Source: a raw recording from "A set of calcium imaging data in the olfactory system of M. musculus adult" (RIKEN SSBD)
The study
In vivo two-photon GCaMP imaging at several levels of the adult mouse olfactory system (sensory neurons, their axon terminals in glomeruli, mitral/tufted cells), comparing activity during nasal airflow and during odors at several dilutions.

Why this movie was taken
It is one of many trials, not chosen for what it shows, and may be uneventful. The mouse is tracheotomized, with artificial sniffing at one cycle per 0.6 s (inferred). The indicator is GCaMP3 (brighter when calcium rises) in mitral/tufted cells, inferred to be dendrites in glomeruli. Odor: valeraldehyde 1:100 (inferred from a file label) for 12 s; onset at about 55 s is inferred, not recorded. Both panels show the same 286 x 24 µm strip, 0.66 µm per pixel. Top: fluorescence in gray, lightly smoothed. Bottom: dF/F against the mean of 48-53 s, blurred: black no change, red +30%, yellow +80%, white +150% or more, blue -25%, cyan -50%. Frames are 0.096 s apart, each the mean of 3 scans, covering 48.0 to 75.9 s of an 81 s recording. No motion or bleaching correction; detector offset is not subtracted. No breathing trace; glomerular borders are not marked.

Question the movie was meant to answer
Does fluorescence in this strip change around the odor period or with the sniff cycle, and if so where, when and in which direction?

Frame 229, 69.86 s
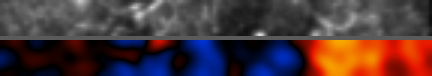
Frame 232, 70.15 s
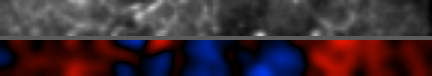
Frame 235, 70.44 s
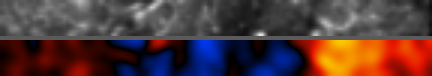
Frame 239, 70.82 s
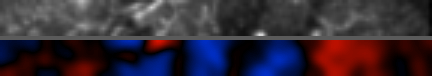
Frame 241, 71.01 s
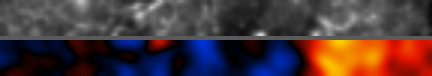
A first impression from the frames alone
Suppressed territory restarts after the expected odor end, builds over several sniffs and is still firing almost 9 s later. Seen: after holding about 10-15% below its mean through 67.75 s, the territory fires one volley per sniff, with crests near the gap of about 27% (68.62 s), 40% (69.29 s), nearly 60% (69.86 s) and 75% (72.26 s), and still 57% at 75.33 s. Its pre-odor rhythm was only about 4%. The slow build-up and long persistence do not fit a single rebound burst. Known: mitral/tufted dendrites can respond to odor offset, possibly through release from inhibition. Inference: either sensory neurons recover from adaptation or receptor block as residual valeraldehyde thins, so that a lower concentration drives them better than the full one, or ordinary airflow input is left at higher gain. Summary-level comparison with three other trials reports the same late volleys, so chance is unlikely. The odor end itself was not recorded.

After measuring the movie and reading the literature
Silenced smell circuit restarts as odor leaves
In one imaged spot of a mouse's smell centre, in all four trials examined, a patch of nerve-cell branches responded hard to a strong smell, went nearly silent while the smell should still have been present, then began pulsing with every sniff around the time the smell should have ended and was still pulsing about 8 seconds later; why it does so was not tested.

First, what could not be tested: odor concentration, sensory-axon activity, clean-air flushing, blanks and weaker dilutions. The cause is therefore inferred. What is seen comes from one field and one territory, in 4 of 4 trials.

This territory of mitral/tufted dendrites answers strong valeraldehyde with a large first response, loses it sniff by sniff, and from about 61 to 67.7 s lies below its starting fluorescence with little, though not zero, sniff rhythm. At about 68 s it restarts. Volleys come once per 0.605 s sniff, grow over several sniffs, peak near 72 s and are only moderately smaller when the movie ends at 75.9 s. My values in the dF/F panel (21, 36, 50, 62, 50%) follow the first reader's. The observation is confirmed.

Restart follows onset by 12.66-12.75 s in all four trials, equal to 21 sniffs. The left territory loses its odor-time sniff modulation between about 67 and 68 s, the best internal sign of odor end. The compact patch, which responded more strongly at onset, stays below baseline, with a late rhythm of only 0.018-0.033.

Averaging three scans, display scaling or the strip excerpt do not readily explain this. Both panels agree, no territory pixel is clipped to black, shifts are below one pixel and the branches lit late are those lit at onset (fine-pattern correlation 0.83-0.90). The excerpt does hide how the activity ends.

Of the first reader's two causes, unchanged airflow input at higher gain is disfavoured. Late volleys run 137-144 degrees, about 0.23 s, ahead of the pre-odor rhythm in 4 of 4 trials, but 26-34 degrees ahead of the early odor response. This survives a wrong clock (88-95 degrees), sub-strips, the other panel and subtraction of the gap. Without a breathing trace, a pump phase change is not excluded.

I favour (about 50%) a sensitive glomerulus overdriven at 1:100 that relays sniffs again at the lower concentration remaining. Against it, phase does not drift as odor should thin, and the left territory shows no clear residual drive. A lasting off-state needing no odor remains possible (about 33%). Nose and bulb cannot be separated.

The nearest opened paper, PMC3578271, reports OFF responses in 2% of responding glomerular regions; mitral off-responses, non-monotonic glomeruli and small uncleared-odor transients are also known. Left as new is the long, growing, sniff-locked restart at an advanced phase. The likely source paper and Lecoq et al. 2009 could not be read, so I call it a new case of a known kind.

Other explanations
1. Off-response proper: release from inhibition, or a changed circuit state, makes clean-air sniffs effective for many cycles (about 33%). For: fluorescence was below baseline, restart follows the apparent odor end, the phase does not drift, and mitral-cell off-responses are known. Against: slow growth and 8 s duration do not suit one rebound burst, though a slow circuit state could do it.
2. Ordinary airflow input at higher gain with unchanged timing (about 8%). Against: phase differs by 137-144 degrees in 4 of 4 trials, in both panels and after subtracting the gap; at least 88 degrees with a wrong clock. Caveat: no breathing trace, so a change of pump phase between 55 and 68 s cannot be tested directly.
3. Odor still delivered at full strength (about 5%). Against: the left territory loses its odor modulation at about 67-68 s. The valve was not recorded.
4. Focus shift, motion or display scaling (about 3%). Against: sub-pixel shifts, same branches, both panels agree, four matching trials. Left open: the left territory's registration worsens late (r 0.77-0.81 at 69-71 s, y shift up to 1 px) and a branch at x 150-172 px brightens, sometimes before odor end.
5. Something else (about 1%).

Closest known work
NEAREST OPENED: PMC3578271 (passages read), mouse bulb imaging: 2% of responding glomerular regions and 3% of responding juxtaglomerular cells gave OFF responses that moved with odor duration. Same: activity at odor end in a glomerular region. Differs: described as a transient rise, dye-loaded juxtaglomerular cells. Left as new: the sniff-by-sniff restart, its growth and 8 s duration, and its advanced sniff phase.
PMC4219419 (passages read): 15 s odors; mitral cells occasionally off-respond, tufted cells adapt fast with no off-response in almost 1000 pairs. Differs: cell bodies, no sniff-resolved restart in the passages.
PMC11908152 (passages read): non-monotonic concentration responses in mitral/tufted glomeruli, linked to sensitivity. Differs: the drop is stated not to be rapid adaptation; no post-odor restart in the passages.
PMC6397952 (passages read): some mitral/tufted cells respond to concentration decrements within a sniff. Differs: two-fold steps over four sniffs.
PMC6597857 (passages read): small post-odor transients under artificial inhalation, put down to uncleared odor. Differs: small, brief.
PMC7335155 (passages read): antagonism in sensory neurons; background only.
NOT OPENABLE: Lecoq, Tiret and Charpak 2009, 'Peripheral adaptation codes for high odor concentration in glomeruli' (PMC6666444; title seen), probably the closest for the shutdown. Patterson et al. 2013 on an odor afterimage is from memory only (a guessed id failed) and may cover persistent post-odor activity.

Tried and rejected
Another dendrite moving into focus: rejected for this territory (sub-pixel shifts, matching fine pattern), less securely for the left territory.
Whole-field change: rejected; the left territory falls. The compact patch is not strictly silent late: 0.018-0.033 against noise 0.004-0.007, lagging the territory by 38-84 degrees, growing towards the shared border, so it may be scattered light or weak activity of its own. I withdraw 'never restarts'.
Airflow rhythm at higher gain: disfavoured.
Pre-odor phase as noise or neighbour bleed: tested and rejected.
Display clipping creating the silence: rejected, no pixel at zero.
Phase drift with thinning odor: looked for, none found; counts against my best explanation.
Fixed-time colour decoding of trials 17 and 19 samples other sniff phases and was not used for comparison.

